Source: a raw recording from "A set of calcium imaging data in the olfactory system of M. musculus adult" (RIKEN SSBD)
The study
Two-photon GCaMP imaging in living adult mice of olfactory sensory neurons (OSNs) and mitral/tufted cell dendrites under controlled nasal airflow and odor. Trials vary airflow rate, odor, dilution, and periodic versus continuous airflow.

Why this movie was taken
It is one of many trials in a series on mechanosensory (airflow) responses, not chosen for its content. It films OSN cell bodies in the olfactory epithelium (site inferred from a folder name) with GCaMP, variant not recorded, brighter when calcium rises. Artificial sniffing runs at one cycle per 0.6 s (inferred). An unnamed odor was probably given; its onset, about 49 s, is inferred from other sampled trials, not recorded. Both panels show the same 509 x 24 µm strip, 0.66 µm per displayed pixel. Top: gray fluorescence, lightly smoothed. Bottom: dF/F against the mean of 42-47 s, blurred: black no change, red +18%, yellow +48%, white +90% or more (clipped), blue -15%, cyan -30%. 282 frames, 0.106 s apart, each the mean of 3 scans, cover 30.0 to 59.8 s of a 60 s recording. No motion or bleaching correction; airflow may move the tissue.

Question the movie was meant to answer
Does calcium in OSN cell bodies change during artificial sniffing and around the probable odor time, and if so in which cells, when and for how long?

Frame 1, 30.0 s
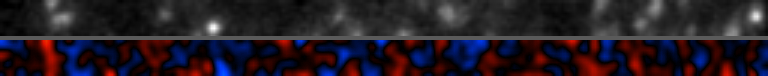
The strip crosses a sheet of olfactory sensory neurons, bipolar cells that each send a dendrite to the nasal surface and an axon to the olfactory bulb. In work on other preparations, each mature neuron mostly expresses one odorant receptor. Receptor binding in the cilia acts through Golf and adenylyl cyclase to raise cAMP, which opens cyclic nucleotide-gated channels. Calcium enters, chloride efflux adds depolarization (PMC3012700), and spikes then open voltage-gated calcium channels in the soma, where GCaMP would report them. In vitro, about half of these neurons also respond to pressure, apparently through the same cAMP cascade (PMC12506969). The trial can therefore ask whether rhythmic artificial sniffs drive somatic calcium by themselves, and whether the probable odor near 49 s recruits particular cells.

At this moment the neurons appear to be near rest. A few compact somata stand out from a dim background, which could mean higher resting calcium, more GCaMP, or simply better focus. Small rises and falls relative to the later 42-47 s reference fill the dim tissue as noise. Those on somata follow cell flanks: the compact bright soma has a deficit on one side and a gain on the other, because the epithelium lies about 0.6 µm along the strip from its reference position. No soma shows a convincing calcium response, and a single frame cannot reveal sniff-locked activity.

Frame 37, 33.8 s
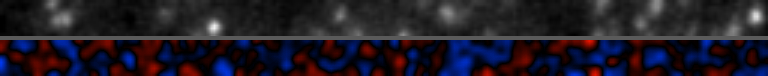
The olfactory sensory neurons show no new calcium response through about six artificial sniffs. The same somata remain visible at nearly the same GCaMP brightness, and none shows a rise that builds and then decays. Calcium is therefore not accumulating from sniff to sniff. A steady airflow-driven load cannot be excluded, because sniffing was presumably also running during the 42-47 s reference. Most of these neurons may be weakly sensitive to pressure, or each sniff may evoke too few spikes to lift somatic calcium above the noise.

The airflow does appear to move the tissue. The epithelium rocks along the strip by roughly 0.1 µm with a 0.6 s period, matching the inferred sniff cycle, so any sniff-locked brightness on a soma's flank is more likely displacement than calcium. A slower drift carries the cells toward their 42-47 s position, which explains why the compact bright soma and the broader one mid-strip repeatedly pair a deficit on one flank with a gain on the other.

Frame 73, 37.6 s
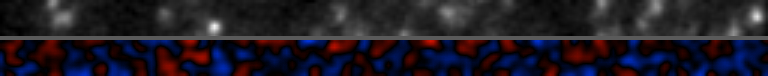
The olfactory sensory neurons remain near rest through about six more inferred sniff cycles. The same somata keep nearly the same GCaMP brightness, and none builds a rise that lasts, so repeated airflow still adds no visible calcium to these cell bodies.

Around 34.5 s, weak positive dF/F spreads over much of the tissue, including dim areas between somata, and is gone within about 0.2 s. Similar gains return near 35.3, 36.0 and 36.8 s, about every 0.8 s, a slower rhythm than the 0.6 s rocking. At 34.5 s the broad mid-strip soma looks smeared, with a deficit on the cell and a gain beside it. A rhythmic shift or focus change of the epithelium explains this better than synchronous firing, which should brighten somata selectively and usually decay more slowly. Breathing could set the 0.8 s rhythm, though nothing in this trial records it. A small shared response to airflow cannot be fully excluded.

The flank pattern around somata varies between samples because the slow drift and the sniff-rate rocking add together.

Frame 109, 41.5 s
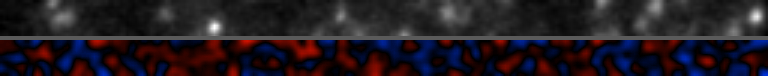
The olfactory sensory neurons stay near rest as artificial sniffing continues. The bright compact somata keep nearly the same GCaMP intensity, and none develops a rise that builds and decays, so there is still no sign of calcium accumulating from sniff to sniff.

The widespread weak gain recurs with a regular beat, near 38.5, 39.2, 40.0 and 40.8 s. The one at 38.5 s is the strongest, lifting somata and dim tissue alike for about 0.3 s while the elongated soma and the broad mid-strip soma show deficits. Firing should raise calcium in cell bodies rather than in the tissue around them. The steady 0.8 s interval therefore points to a physiological movement, probably breathing, that carries cells slightly in and out of focus. The strongest gains may fall where this rhythm and the 0.6 s sniff-rate movement coincide, which would occur about every 2.3 s.

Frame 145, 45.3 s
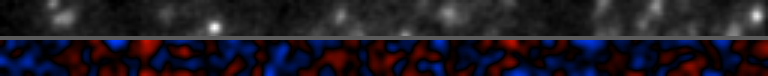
The olfactory sensory neurons are still near rest, with artificial sniffing continuing, as the 0.6 s rocking of the tissue suggests, and the probable odor still about 4 s away. The same somata hold nearly the same GCaMP brightness and none builds a calcium rise across successive samples. Because most of this interval lies inside the 42-47 s reference, a steady elevation would be hidden in dF/F, but the unchanged raw brightness argues against a large new one.

The brief, weak gain over much of the dim tissue keeps its 0.8 s beat, near 41.7, 42.5 and 43.4 s. At 43.4 s the broad mid-strip soma, a smaller soma nearby and the bright soma at one end show deficits. Shared firing should raise calcium in cell bodies rather than lower it, so this strengthens the explanation by rhythmic focus shift or displacement.

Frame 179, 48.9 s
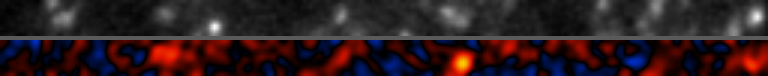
A few olfactory sensory neurons now raise calcium while most stay near rest, the first selective change in this trial. The earliest is a small body on one flank of the broad mid-strip soma. Its GCaMP leaves baseline at about 48.4 s and climbs steadily to roughly 40-50% by 48.9 s, when it also brightens in the raw signal, so that "soma" may be two adjacent neurons. The dim soma near the compact bright one follows from about 48.7 s and reaches 20-25%. The elongated soma between these sites and the bright end soma are just leaving baseline at 48.9 s, with weaker gains.

The compact bright soma barely changes and the mid-strip gain has no strong opposing deficit. The gain also keeps building after the widespread 0.8 s gain at 48.2 s has passed, so tissue movement fits poorly. The timing, close to the inferred odor onset and slightly ahead of it, suggests receptor-driven cAMP signaling and spiking in a responsive subset. Airflow-evoked or spontaneous firing could look the same, and persistence is still untested.

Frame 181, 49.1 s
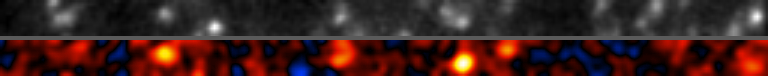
A subset of olfactory sensory neurons is now loading calcium, each at its own pace. The small body on the flank of the broad mid-strip soma climbs in successive samples from roughly 45% to near 80% in 0.2 s and now stands out in raw GCaMP. This supports two adjacent neurons, only one of them strongly active. The dim soma near the compact bright one follows, reaching about 50%. Weaker gains of about 30% build on the elongated soma between these sites and on a small, faint spot beyond the mid-strip pair.

These rises grow in place and mostly centre on cell bodies, without matching deficits, so calcium entry now explains them better than a focus shift. Spiking probably opens somatic calcium channels, and the staggered strengths could reflect different receptor affinities or odor access. The compact bright soma stays nearly flat, arguing against a uniform airflow effect. Selective pressure-sensitive firing remains possible, and the diffuse gain near the end soma is less certain.

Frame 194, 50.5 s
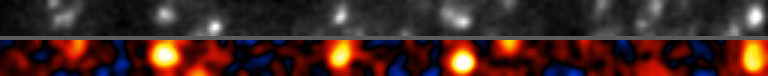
At least four olfactory sensory neurons now hold raised calcium, and most are still gaining, which answers the persistence question for this interval. The small body of the mid-strip pair leads, reaching the display ceiling near +90% by about 49.5 s. Its raw GCaMP keeps brightening after that, more slowly, so calcium is still entering beyond what dF/F can show. The dim soma near the compact bright one climbs more gradually, to nearly the same displayed level. The elongated soma keeps gaining throughout, from about 45-50% at 49.7 s to about 70% at 50.5 s, and the end soma follows to a similar level. That end gain, which I called uncertain, now centres on a cell that also brightens in raw GCaMP.

Fainter responders join them at roughly 30-40%: the spot beyond the mid-strip pair, a spot beside the dim cluster near the opposite end, and a cell at the strip's edge beside the compact bright soma.

None of the four strong responders decays over about two inferred sniff cycles. Continued receptor-driven spiking probably adds calcium faster than it is cleared, with slow indicator decay smoothing the result. The compact bright soma and the other mid-strip partner stay nearly flat, so selective odor activation fits best, though selective airflow sensitivity is not excluded.

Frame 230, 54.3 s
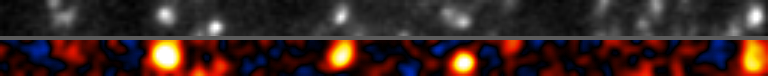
The responding olfactory sensory neurons have passed from shared rise to separate time courses. The dim soma near the compact bright one reaches the display ceiling by about 51 s, but its raw GCaMP shows calcium still loading until about 52.5 s, then easing to roughly 85% of its maximum by 54.3 s. The elongated soma and the end soma peak near 52 s and lose about a fifth. The small mid-strip body, the earliest strong responder, levels off first, at about 51-51.5 s, and has lost over a quarter of its peak by 54.3 s, though it remains well above baseline.

Weaker cells fade sooner. The spot beyond the mid-strip pair, the one beside the dim cluster near the opposite end, and the cell at the strip's edge beside the compact bright soma all peak near 51-52 s at roughly 40-50%. By 54.3 s they are at about 20-30%, near half their peaks.

These differences probably reflect receptor affinity and adaptation; in other work, calcium-calmodulin desensitizes the cAMP channels (PMC12549891). Falling odor is possible too, since its offset is unknown. The compact bright soma changes by only about 10%, so the response remains selective.

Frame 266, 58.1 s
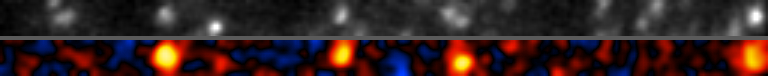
All four strongly responding olfactory sensory neurons remain loaded with calcium about nine seconds after the response began, but the balance has shifted from gain to slow clearance. The dim soma near the compact bright one falls steadily through the interval, from about 85% to 50% of its peak, and drops below the display ceiling near 57-58 s. The small mid-strip body falls to a similar fraction, about 70% above baseline at its centre. The elongated soma and the end soma ease less, holding nearly 60% of their peaks. The compact bright soma stays steady, which argues against bleaching or a general focus drift.

Decay over several seconds suggests that firing is weakening rather than stopping abruptly, probably through adaptation or lingering odor, although slow calcium extrusion or indicator kinetics could contribute. The weak responders clear proportionally further: the spots beside the dim end cluster and beyond the mid-strip pair, and the cell at the strip's edge, fade continuously to below 20%, close to background.

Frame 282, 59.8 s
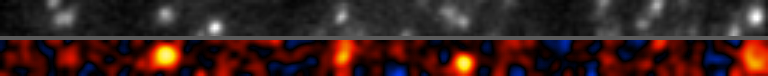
Four olfactory sensory neurons still hold raised calcium when the recording ends, a little over 11 s after the first of them began to rise, so full recovery is never seen. The dim soma near the compact bright one remains strongest at about 65-70% in dF/F, and the small mid-strip body has eased to roughly 55%. In raw GCaMP these two keep about 40% of their peak rises, while the elongated and end somata keep a little over half. The elongated soma falls to roughly 40% only in the last sample, where its gain also looks stretched, so a brief shift is as likely as faster clearance. The weak responders keep about a quarter of their peaks or less, barely above background.

Over the trial, more than 18 s of presumed sniffing evoked no clear somatic calcium rise, then a small subset responded near the inferred odor onset. Tissue rocking at the 0.6 s sniff period kept a similar size and timing before, during and after that onset, which argues against a gross change in the airflow rhythm as the trigger. Odor-driven cAMP signaling and spiking fit best, with slow clearance or lingering odor sustaining the signal. Without a recorded stimulus or a control without odor, a subtler change in airflow remains possible. No sniff-locked calcium emerged from the somata once tissue movement was allowed for, but transients of only a few percent per sniff could be missed.

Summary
Olfactory sensory neurons turn odor, and in some cells airflow pressure, into cAMP. In other work, cAMP opens cyclic nucleotide-gated channels, and the resulting spikes bring calcium into the soma, where GCaMP reports it. From 30 to about 48.3 s, presumed sniffing evoked no visible somatic rise. The epithelium itself rocked by about 0.1 µm every 0.6 s, matching the inferred sniff cycle, and weak diffuse gains recurred about every 0.8 s with deficits on some cells. Both are probably tissue movement or focus shifts. A small subset then responded. The small body of the mid-strip pair left baseline at about 48.4 s and reached the display ceiling by about 49.5 s. The dim soma near the compact bright one, the elongated soma and the end soma followed within about 0.5 s and rose until about 52-52.5 s. Three fainter sites rose to roughly 40-50% and faded sooner. The four strong responders declined slowly but kept about 40-55% of their peak rises near 59.8 s. Neighboring somata, including the compact bright one, changed little. Receptor-driven firing in selected neurons, followed by adaptation or slow calcium clearance, fits best.

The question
Partly answered. Somatic calcium clearly rises in four neurons near the probable odor time, and three fainter sites rise and largely fade within about 8 s. The 48.9 s frame shows the earliest strong responder, 54.3 s shows all four active, and 59.8 s shows them still raised about 11 s after onset, so full duration is unknown. The 30.0 and 41.5 s frames show no comparable response during presumed sniffing. With movement allowed for, no soma showed calcium locked to the 0.6 s cycle before 48.2 s; transients near 10% per sniff should mostly have shown, but a few percent could be missed. A steady airflow-driven load cannot be judged without a no-airflow baseline. Odor is the likely cause but not proven: its onset is inferred, the first cell rose about 0.6 s before 49 s, and no odor-free control is available. The sniff-rate tissue movement did not visibly change at onset, which argues against a large airflow change.

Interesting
1. The responders differ in time course: the small mid-strip body rises and levels off first, about 1 s before the dim soma, while weaker responders peak with the others but clear proportionally faster. Receptor affinity, adaptation or odor access could differ. The difference is fairly certain because raw brightness goes beyond the dF/F ceiling; the cause is a guess. Repeated trials and dilutions, with longer recordings, would test it.

2. In the mid-strip pair, one body responds strongly while its apparent partner stays nearly flat. This fits neighbors expressing different receptors. I am moderately sure they are two cells; a z-stack, an odor panel and single-cell sequencing would settle it.

3. The compact bright soma changes by only about 10%, whereas an initially dim soma responds strongly. High resting brightness could mean more GCaMP, raised calcium or a near-saturated indicator hiding a response, or the cell may simply lack a matching receptor. The near-flatness is clear; its meaning is not. A calcium-independent reference fluorophore, forskolin and other odors could separate these.

